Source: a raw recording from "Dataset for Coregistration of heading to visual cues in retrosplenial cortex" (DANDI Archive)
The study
The authors image calcium activity in retrosplenial cortex of awake, head-fixed mice inside a motor-turned, air-floated chamber with visual cues on its wall, to ask how the region relates the sense of heading to visual landmarks. Local neurons, or axons from the anterodorsal thalamus or higher visual areas, were recorded.

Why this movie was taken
It is one of many recordings, not chosen for its content. Female mouse SKKS093; two-photon imaging of anterodorsal thalamic axons and boutons, virally labelled with GCaMP (6s in the file, 7b in the paper), brighter when active. The chamber has identical cues on opposite walls; lighting is not recorded. One grey fluorescence panel, 1.82 µm per pixel (field about 690 µm). 180 frames, 0 to 53.7 s, about 0.3 s apart, each averaging 3 raw frames, pixels binned 2x2, lightly smoothed, fixed contrast; no motion or bleaching correction. Timing assumes 10 raw frames/s (the file's rate field says about 20). The excerpt is raw frames 3708-4247 of 7550. Chamber still 0.0-3.8 s, then turning at about 20 degrees/s to the end; back at starting heading at 22.0 and 39.9 s.

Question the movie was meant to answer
Does the axons' fluorescence change with chamber rotation or heading, and if so, where and when?

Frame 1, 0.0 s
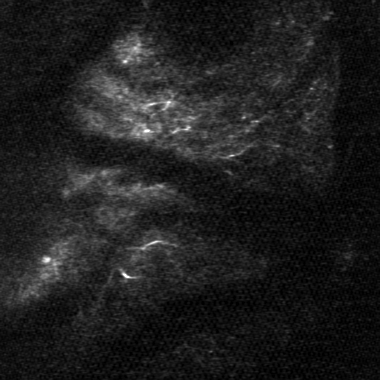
The axons filmed here come from anterodorsal thalamic neurons and end in retrosplenial cortex, where they deliver the brain's compass signal. In freely moving rodents, many anterodorsal cells fire only when the head points in one preferred direction; vestibular input updates that signal and visual landmarks anchor it. Here the head is fixed and the chamber turns, so any update must come mainly from vision or from the mouse's own movement. Spikes reaching an axon open calcium channels, and GCaMP brightens, then fades more slowly than the spikes themselves. A heading-tuned axon should therefore flare once per roughly 18 s turn, or perhaps twice, because opposite walls carry identical cues. Changes in arousal would more likely brighten many axons together.

For now the chamber is still. A few axons stand out as thin curved stretches, and compact bright spots are probably boutons or axons crossing the focal plane. The hazy patches around them are probably dense, unresolved arbor, in and out of focus. The dark band between two labelled territories is probably the shadow of a surface vessel. One frame cannot separate firing from strong GCaMP expression, so these bright axons may be active or simply well labelled; this is the stationary reference.

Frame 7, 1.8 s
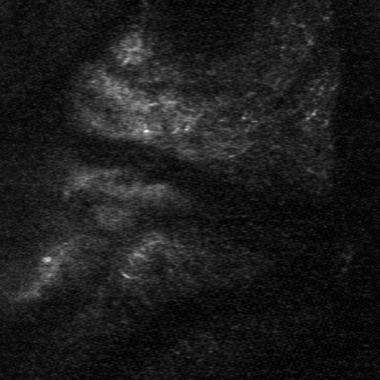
Many axons lose much of their fluorescence while the chamber is still, so rotation during this interval cannot be the cause. The arched axon and the hooked one below it, the pair of bright stretches in the territory across the dark band, and the curved stretch at that territory's edge dim together, each losing roughly half its signal above the surrounding haze by about 1.8 s. A steady fade over one to two seconds is what GCaMP would show if these axons had just fired and calcium was being pumped out and buffered; if so, they were active at the start, and 0.0 s is not a resting baseline.

The fade is broad but uneven. The haze in both territories also dims, by roughly a tenth to a sixth, and the spot in the far patch loses about a fifth of its brightness, while the compact spot beside the band barely changes during the first second. Fine structures also appear beside the arch and small spots brighten near the far edge of the larger territory. These may be other axons starting to fire, but a slight change in focal depth could also swap one set of axons for another. The field stays in register, which excludes a sideways shift but not a small axial one.

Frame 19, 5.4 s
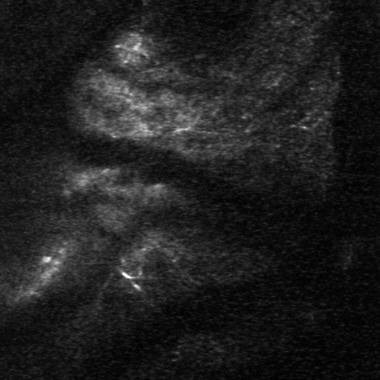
The labelled axons as a population brighten within about 0.6 s of the chamber starting to turn. Their fluorescence drifts down until 4.2 s, to about a fifth below its starting level, then climbs by more than a quarter by 5.1-6.0 s in both territories. The hooked axon reappears by 4.8 s and by 5.4 s, about 30 degrees into the turn, shines along a longer stretch; thin branches stand out in the rounded patch and along the larger territory's band-side part, and the elongated patch brightens too. GCaMP probably reports fresh spiking here, driven by moving cues or by arousal at movement onset; heading tuning needs repeats at the same angle. The same fall at rest and rise at turn onset occurs in three other recordings of such axons from this data set, at different starting headings, so it is tied to the turn, not to one direction. The hooked axon also faded earlier without any heading change, so heading alone cannot explain it.

Before the turn, fine axons continued to fade into haze, the compact spot beside the band last. Falling activity would do this, but so would a small focal shift, and movement at turn onset could bring axons back into focus. The lasting spot in the elongated patch argues only against large shifts.

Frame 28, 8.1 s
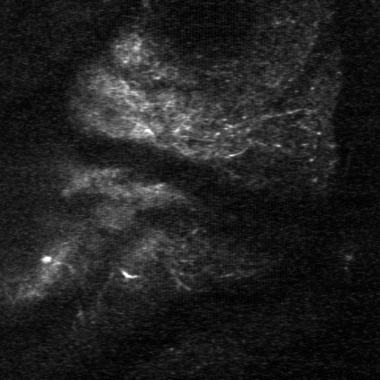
A different set of axons lights up as the turn proceeds. At 5.7-6.0 s, about 35-40 degrees in, a thin axon below the rounded patch and a short stretch midway along the larger territory are bright, joined by a row of small spots, probably boutons. The thin axon fades within about a second and the short stretch by 7.8 s. Between 7.2 and 7.8 s, about 65-75 degrees in, long axons emerge in that territory's far half and a branched one beside the hook; by 8.1 s a curved axon at the band edge brightens too.

Such a succession is what axons with different preferred headings would produce, each firing as its direction passes. However, several long axons appearing together in both territories also suits a focal shift. The hook's bright segment and the spot in the elongated patch persist, so they show no narrow tuning so far. The test is whether these axons return near 26 s, or also near 17 s if the duplicated cues drive them.

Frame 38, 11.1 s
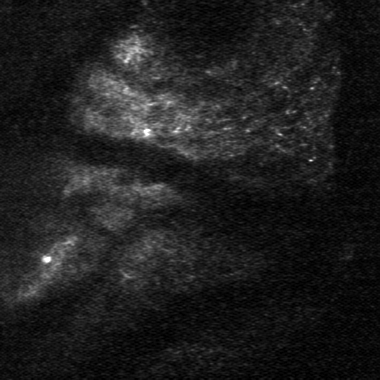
Most axons that lit up during the first quarter turn now fall dim, and a brief new group fires in between. By 8.7-9.0 s, about 100 degrees in, a short axon midway along the larger territory and fine fibres over the dark band brighten. The fibres fade by about 10 s, the short axon more slowly. The long far-half axon is already fading at 8.7 s, and the curved band-edge axon lasts until about 10.5 s.

The hook dims steadily from 9.0 s to a faint remnant at 11.1 s. It stayed above half its peak from about 5.0 to 10.2 s, roughly 105 degrees of turn. That is broad, though slow clearance of calcium would stretch a narrower burst, so it could still be a preferred heading passing. However, fine axons fade in both territories, and the band-edge streak becomes a compact spot, so focal drift may contribute. If tuning is real, the hook should return near 23-28 s, or also from 14 s if both cues drive it.

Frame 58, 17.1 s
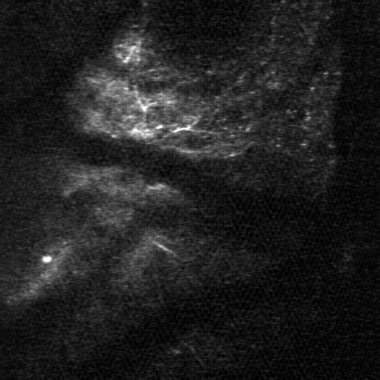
A new, much stronger set of axons lights up near three quarters of a turn, after a quieter stretch. Around the half turn, at 12.6-13.2 s, thin fibres fan out across the dark band and fade by 15.0 s, like a brief calcium rise and clearance. A curved axon on the larger territory's band edge brightens with them but persists, so it is not sharply tuned. A straight axon through the rounded patch, bright from 11.7 s, also lasts to the end of the interval. At 15.3-15.9 s, about 230-240 degrees in, a thin straight fibre in the far half appears for less than a second. Then, within 0.3 s at 17.1 s, a Y-shaped axon and long band-edge fibres emerge in the larger territory, as does a straight axon across the band, and a bent stretch already visible at 16.8 s brightens sharply.

This is a half turn after the long and branched axons appeared near 8 s, but those axons do not light up again, and the hook shows no return from 14 to 17 s, so half-turn repeats driven by the duplicated cues are not seen. So abrupt an onset suits a burst of spikes, perhaps with arousal; as it spans both territories while the compact band-side spot dims, a focal shift remains possible.

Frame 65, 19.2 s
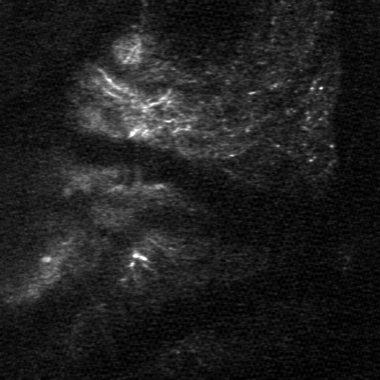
The axons that lit up near three quarters of a turn give way to another set within about two seconds, or 40 degrees. Across the band, the straight axon loses half its signal by 18.0 s as a compact branched one appears beside it and builds through 19.2 s. In the larger territory, two oblique axons near the rounded patch emerge at 18.3-18.6 s and strengthen for about 0.6 s, while the Y-shaped axon's stem fades slowly, the bent stretch breaks into short pieces and the long band-edge fibres dim. More spots, probably boutons, brighten at the far edge.

Different preferred headings could produce this handover, with GCaMP clearing in one group as another fires. The spot in the elongated patch, bright until now, declines too, but gradually from 17.1 to 19.2 s and not at the moment the others switch. Gains spread over several frames and slow losses fit separate calcium rises and decays somewhat better than a single axial shift, which would swap structures together, though a slow focal drift is not excluded. If these axons are heading-tuned, they should return near 36-37 s.

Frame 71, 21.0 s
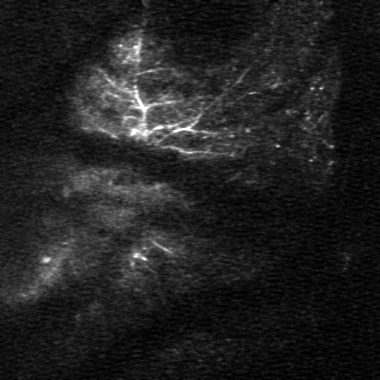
A branching set of axons lights up abruptly, about 25 degrees before the chamber returns to its starting heading. Until 20.4 s the previous group mainly fades, fitting calcium clearance. By 20.7 s a trunk running from the rounded patch to the band edge appears with its side branches, a forked stretch and the band-edge fibres; trunk and fork gain about half their full range within 0.3 s. All are brighter at 21.0 s, when a long thin branch also reaches toward the far half. Spikes invading one arbor, or a few arbors together, would raise GCaMP in connected branches this synchronously.

The far-edge boutons and the elongated patch's spot stay in place, making this a strong case for real firing, though a small focal shift remains possible. The trunk and forked stretch lie exactly where the Y-shaped axon and bent stretch lay at 17.1 s, so these axons have fired twice about 75 degrees apart, which fits neither one narrow preferred heading nor half-turn cue repeats. The same straight axon across the band brightened with them both times, so a shared input, arousal or movement may drive them together.

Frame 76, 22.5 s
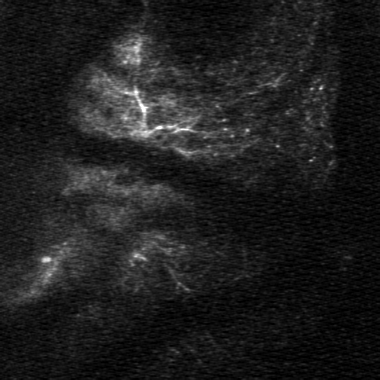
The branching axons now lose fluorescence unevenly as the chamber passes its starting heading. The long thin branch toward the far half loses half its signal in about a second and is mostly gone by 22.5 s. Side branches sink into haze, while the trunk and the band-edge fork dim but persist at 22.5 s. Thin branches can clear calcium faster because of their high surface-to-volume ratio, but separate axons stopping at different times, or a small axial shift, would also do this. The uneven fade weakens my suggestion of one synchronous arbor, yet a rise within 0.3 s followed by a fall over seconds is the shape of a calcium transient.

Across the band, a thin forked axon appears at 21.3 s, is brightest around 21.6-21.9 s and is dimmer by 22.5 s, while the straight axon beside it fades. This opposite timing argues against a uniform arousal effect. The forked axon lies where the branched one beside the hook lit up at 7.5-7.8 s, about 70 degrees into the first lap, so it has now fired at two headings some 80 degrees apart.

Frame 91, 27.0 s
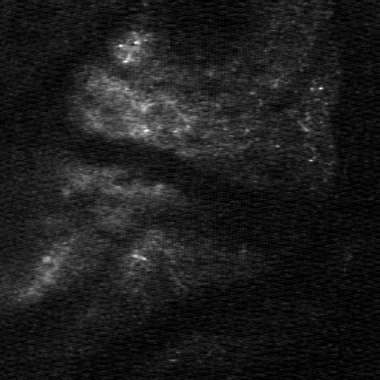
The axons change over again in the first quarter of the second lap, without a clear repeat of the first. The trunk fades through 23.4 s and is lost by about 25 s. The bent stretch midway along the larger territory brightens again at 24.0-24.3 s, about 45 degrees in, close to where it lit up in the first lap (33-45 degrees); but it also fired at 17 and 21 s, so it is not tuned to that heading alone. A separate short axon beyond it appears at 24.0 s, peaks near 24.9 s and is nearly gone by 26.4 s.

Other predictions fail: neither the hook nor the long far-half axon returns by 27.0 s. Across the band, the forked axon brightens again, peaking near 24.6 s, together with the compact branched axon last bright at 19.5 s, so neither has a single preferred heading. A thin straight fibre in the far half shines at 23.7-25.2 s. It is probably the one seen at 15.3-15.9 s, now about half a turn away, as duplicated cues would allow, although it was silent near this heading in the first lap. By 27.0 s most fine axons are haze and the elongated patch's spot has dropped sharply, while spots in the rounded patch have sharpened; focus probably contributes.

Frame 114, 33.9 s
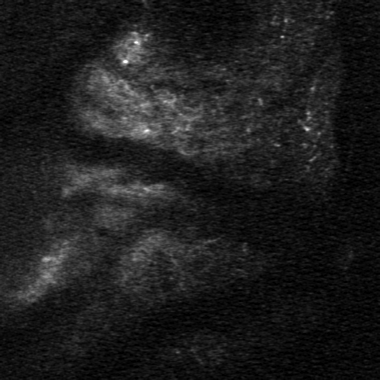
Few axons fire strongly enough to stand out as the chamber passes from about 100 to 240 degrees of the second lap. The compact bright axon across the dark band is dim by 28.2 s and gone by 29.4 s, fitting calcium clearance. A short stretch midway through the larger territory and a few spots near its band side sharpen at 28.8-29.4 s, but most of that stretch is haze again by 31.5 s.

The clearest event is in the far half, where a thin straight fibre appears at 31.5-32.1 s and again at 33.3-33.6 s, beside two newly bright spots, probably boutons. It follows the same line as the fibre at 15.3-15.9 s and is again bright near 230 degrees, a first real hint of heading tuning. It also shone near 35-65 degrees of this lap, about half a turn away, which the duplicated cues could explain but a single preferred heading could not. Against tuning elsewhere, no fan of fibres returns near 31 s, and neither the straight axon across the band nor the curved band-edge axon lights up by 33.9 s. The band-edge bouton stays visible throughout, so it is untuned or simply well labelled; spots changing in both patches keep a focal shift possible.

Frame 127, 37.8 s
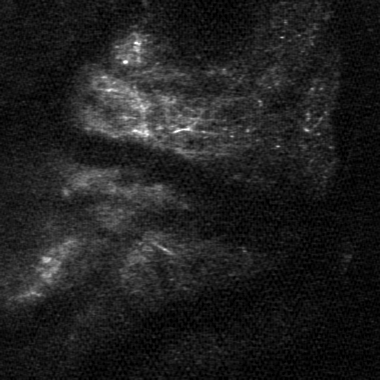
A branching set of axons begins to light up about 40 degrees before the second lap ends. Bright stretches near the rounded patch and a bent one at the band edge emerge from 37.2 s. By 37.8 s the bent stretch and part of the forked axon are bright, the trunk is just rising out of the haze, and the straight axon across the band reaches nearly its full brightness. The set at 20.7-21.0 s had the same layout near the same heading, and the straight axon brightened with it then too, as GCaMP would report if these axons prefer that direction or share an input that recurs there.

However, fine structure also sharpens in the elongated patch, so arousal or focus, perhaps shifting in step with rotation, could contribute. The same axons also fired at 17.1 s, about 265 degrees into the first lap, yet they stay silent at that heading near 35 s; only a short axon and probable boutons brighten then, the axon fading by 36.0 s. Nor do the two oblique axons return near 36-37 s. The band-edge bouton dissolves into haze by 36.0 s, before the bent stretch appears there.

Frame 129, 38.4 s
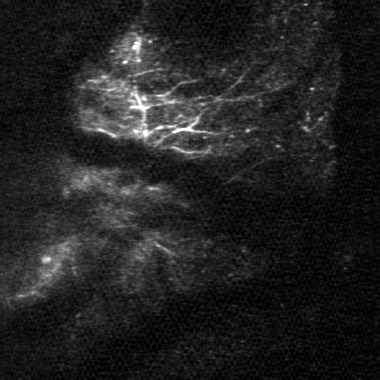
The branching axons now brighten strongly about 30 degrees before the second lap ends, strengthening the case for heading-related firing. At 38.1 s the trunk, the forked axon and the band-edge fibres stand out; by 38.4 s side branches and two long thin branches toward the far half join them. Spikes cross such an arbor in milliseconds, so this order probably reflects thin branches becoming visible later as calcium and GCaMP signal build, not slow conduction or growth.

Trunk, fork and band-edge fibres follow the same paths as at 21.0 s, so they are very probably the same axons, and their onset matches the first lap to within roughly 10-15 degrees. The straight axon across the band had already risen at 37.8 s and stays bright without growing further, so it fires with the set, just slightly ahead. Haze gives way to sharp axons, and spots in the rounded and elongated patches change too, so a focal shift locked to rotation could also repeat once per lap; but the large jumps within single frames are what bursts of spikes would give.

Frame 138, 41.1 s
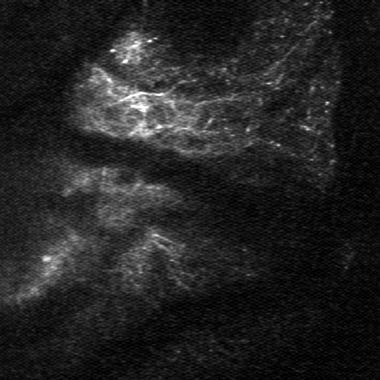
The branching axons fade as the chamber completes its second lap, in much the same order as in the first. The long thin branches toward the far half are mostly lost by 39.6 s, and the forked axon and band-edge fibres sink into haze between 40.2 and 41.1 s, while the trunk is still bright at 41.1 s. A repeated rise and slower fall around the same heading is what GCaMP would report if these axons fire near that direction and then clear calcium, faster in thin branches.

A new group takes over just after the start of the third lap. The two oblique axons near the rounded patch, last bright at 19.2 s, return at 40.2 s, some 55 degrees later in the lap. An arched axon crossing the trunk is visible by 40.8 s and strengthens. Across the band, the thin forked axon returns faintly at 40.5-41.1 s, about 10-25 degrees into the lap, near its 21.3-21.9 s heading, and a different forked pair sharpens above it. The forked axon has also fired near 50 and 70 degrees, so this repeat is weak evidence for tuning. Fine fibres also emerge in the far half while spots in the rounded patch rearrange, so a small focal shift repeating with rotation remains an alternative.

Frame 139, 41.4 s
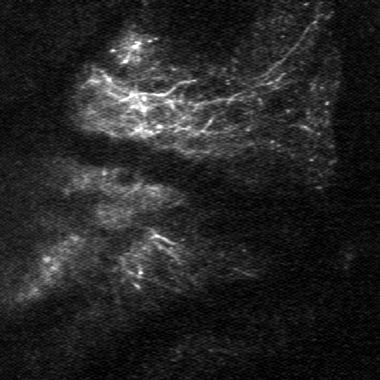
The arched axon and a long far-half axon brighten sharply, about 30 degrees into the third lap. The arch, clearest in its middle at 41.1 s, now shines along both arms; the far-half axon, already faintly visible at 41.1 s, joins a stretch nearer the band into what is probably one fibre some 300 µm long. A spike burst sweeping each axon would load calcium along its whole length almost at once, and GCaMP can rise this quickly. A short oblique axon midway along the territory also sharpens, but it lies beyond the bent stretch that brightened about 40-45 degrees into both earlier laps and points another way, so it is not a repeat.

The far-half axon takes a different course from the one seen near 75 degrees in the first lap and was not lit at this heading in either earlier lap, so it gives no support for tuning. Across the band, one arm of the forked pair strengthens and two spots appear while its far tail fades, and the elongated patch's spot dims. Gains and losses together in both territories could come from a small axial shift, but a whole fibre rising along its length over two frames suits firing at least as well.

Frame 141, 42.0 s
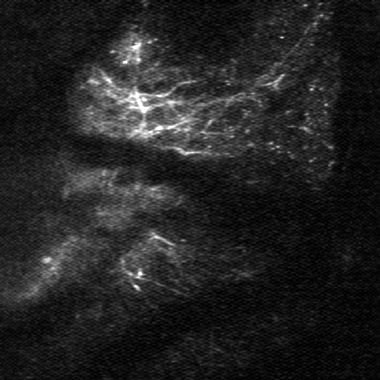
The trunk and a band-edge axon of the branching set brighten again beside the still-bright arched axon, about 40 degrees into the third lap. By 41.7 s the trunk, which had faded only partly since the lap ended, and the band-edge axon are rising. By 42.0 s the trunk, its side branches, an oblique stretch running from the band side and the band-edge axon are bright. The arch has dimmed little, and the long far-half axon has lost about a third of its signal, a pace that calcium clearance could give.

The trunk has thus fired again some 70 degrees after its 38.4 s burst, much as it fired twice about 75 degrees apart around the end of the first lap, which weakens my case for tuning to a single narrow heading. Only part of the set returns: the bent stretch stays dim, and so does the straight axon across the band that accompanied the earlier bursts. So the set contains several axons that can fire separately, and because the trunk and its neighbours stay sharp throughout, a focal shift alone explains this poorly. Across the band one arm of the forked pair fades as a thin fibre beside the bright spots sharpens, so a small axial shift may still contribute there.

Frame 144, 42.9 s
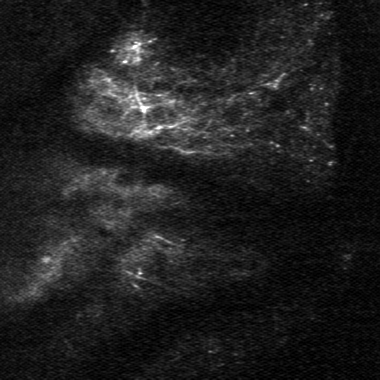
The branching axons lose fluorescence from their thin branches first, while the trunk and the beaded stretch along the band side stay bright, about 60 degrees into the third lap. By 42.3 s the curved side branch, the long branch toward the far half and the short oblique axon midway along the territory are weaker; by 42.9 s most of their length is haze. The band-edge axon dims more gradually.

Two earlier fades followed a similar order, at different headings, so the sequence probably reflects the axons themselves, or their depth, more than compass direction. Thin branches would clear calcium sooner if firing has slowed, while the trunk may still be active or simply hold more GCaMP.

Across the band, the straight axon and the lower bright spot also dim, with no new set replacing them. The arch and the long far-half axon decline by similar small steps from frame to frame, without an abrupt drop. Steady losses without clear gains fit falling activity better than an axial shift, which would be expected to bring other axons into view.

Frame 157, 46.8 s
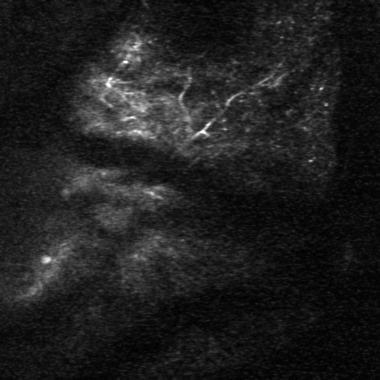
The axons change over again between about 60 and 140 degrees of the third lap. The trunk, the beaded band-side stretch and the band-edge axon fade gradually through 44.1 s, fitting calcium clearance. By 45.0 s, near 100 degrees, a different axon stands out over roughly 200 µm from the band edge into the far half, and a straight axon lights up through the rounded patch between two spots, probably its boutons, until about 46.5 s. The long axon dims by 45.9 s and then brightens again to a second peak at 46.8 s, when its branch point is brightest. A wavy axon beside it does the same, first at 45.0-45.3 s and more strongly at 46.5-46.8 s. Two rises in step suggest two bursts of firing about 1.5 s apart, perhaps from connected or commonly driven axons.

Heading tuning gains little: no such pair was seen at this angle in the second lap, when few axons stood out. Across the band, fine axons dissolve into haze while a short stretch near the band and the elongated patch's spot sharpen. These opposite changes mean a small axial shift may contribute, though it would not readily give two matched peaks.

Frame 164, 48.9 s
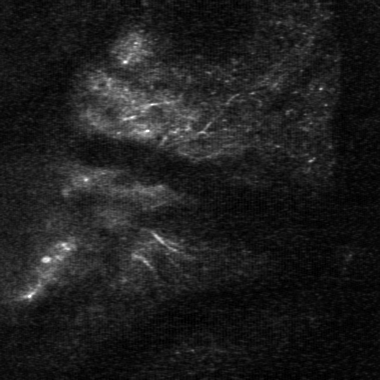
Axons across the dark band take over as the long far-half axon falls silent or leaves focus, between about 140 and 180 degrees of the third lap. Two roughly parallel fibres emerge there at 47.1 s, are sharp by 47.4 s, peak near 48.3 s and dim only modestly by 48.9 s, as renewed spiking would produce. The wavy axon fades over about 2 s into haze by 48.9 s, and the long axon fades over a similar time to a thin beaded remnant, a pace that suits calcium clearance.

The new fibres and a curved band-edge axon, clearest around 48.0-48.3 s, recall the fan and curved axon seen near the half turn in the first lap, but they run along different lines and start about 30 degrees earlier, so they are not a repeat, and no fan appeared in the second lap. Heading tuning therefore gains nothing here. Meanwhile, probable boutons sharpen along the band edge and in the elongated patch, whose main spot stays in place, as the short stretch across the band blurs. The slow, separate rises and falls favour firing; a small axial shift may add to them.

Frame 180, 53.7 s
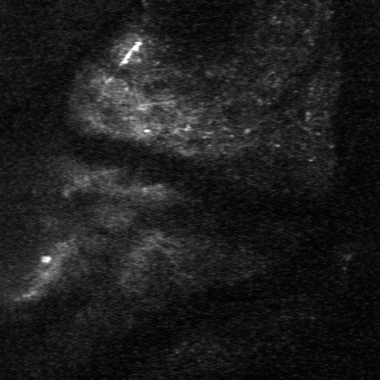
A single axon in the rounded patch now gives one of the brightest responses of the movie, between about 220 and 275 degrees of the third lap. It appears at 51.0 s, strengthens to a plateau by 51.9-52.2 s as a thin continuation into the larger territory appears, and stays bright to the end, as repeated spiking would keep GCaMP calcium-loaded. The same axon was bright more weakly at 45.0-46.2 s, near 100-130 degrees. The straight axon in this patch in the first lap (11.7-17 s) ran close by along a slightly different line, so this flare is no clear repeat.

In the far half, the thin straight fibre returns at 51.6-52.5 s, about 235-250 degrees in. It has now lit up near 230-240 degrees in all three laps, the closest match to one heading in this movie, although it also shone once about half a turn away. Across the band, the thin forked axon of 21.6 and 24.6 s fires again at 49.8 s, near 200 degrees, and fades over about 1.5 s; having fired near 70, 350, 20, 50 and now 200 degrees, it has no single preferred heading.

Most other fine axons sink into haze while two compact spots persist, so an axial shift may contribute. Overall, axon fluorescence falls at rest, rises when the chamber starts turning, and then changes axon by axon; repeats at one heading are few.

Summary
Anterodorsal thalamic axons carry head-direction signals to retrosplenial cortex; spikes load them with calcium and GCaMP brightens. With the head fixed, vision or the mouse's own movement would have to update that signal as the chamber turns. Axons already bright at 0.0 s fade while the chamber is still, and labelled tissue dims by about a fifth until 4.2 s. Within about 0.6 s of turning it starts to brighten, by more than a quarter at 5-6 s. Sets of axons then replace one another, often within one or two seconds. A Y-shaped axon and band-edge fibres appear at 17.1 s and belong to a branching set that fires again at 20.7 and 38.1 s, and in part at 42.0 s. Few axons stand out at 27.0-33.9 s. An arched axon and a long far-half axon flare at 41.4 s, another long axon at 45.0-47.4 s, and one axon in the rounded patch from 51.0 s to the end. The branching axons gain about half their range within 0.3 s but lose it over one to two seconds, as calcium transients do, so firing probably causes much of this turnover; small axial shifts may add to it.

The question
The movie answers partly. Turning: yes. Fluorescence declines at rest and rises at turn onset in both territories, and the same happens in three other recordings of such axons starting at other headings; whether moving cues, arousal or movement drive it is not shown, and a focal shift at onset is not fully excluded. Heading: only candidates. A thin fibre in the far half shines near 230-240 degrees of all three laps (15.3-15.9, 33.3-33.6 and 51.6-52.5 s), but also at 23.7-25.2 s, about half a turn away, which identical cues on opposite walls could explain. The branching set between the rounded patch and band edge fires about 30 degrees before the end of both laps (21.0 and 38.4 s), but also at 17.1 s and partly at 42.0 s, so one narrow preferred heading does not fit. The hook, the fan and the thin forked axon across the band show no single heading. With two and a half laps and many axons compared, one or two coincidences could arise by chance, so tuning is unproven.

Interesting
1. Thin branches fade before trunks at 21.3-22.5, 39.6-41.1 and 42.3-42.9 s, with half-times of about 1 s against 2 s after the 21.0 s burst. They may clear calcium faster, or leave focus first. The order is fairly certain, its cause is not. Fast volumetric imaging with a calcium-insensitive red label would separate these.

2. A straight axon across the dark band brightens with the branching set at 17.1, 20.7 and 37.8 s, though the two lie some 200-300 µm apart, yet stays dim when the trunk fires at 42.0 s. They may be branches of one neuron, or neurons sharing an input. Confidence in the coincidence is good, in its cause low; tracing single labelled axons, or correlating many more bursts with pupil and movement records, would test it.

3. The thin forked axon across the band fires at 7.5, 21.6, 24.6, 40.8 and 49.8 s, at widely different headings, while its neighbours often change the opposite way (21.3-22.5 s). This argues against uniform arousal and may mean separate inputs, or a compass that drifts when identical cues make direction ambiguous. Confidence is low; recording more axons at once, with one distinctive cue and then in darkness, would test it.

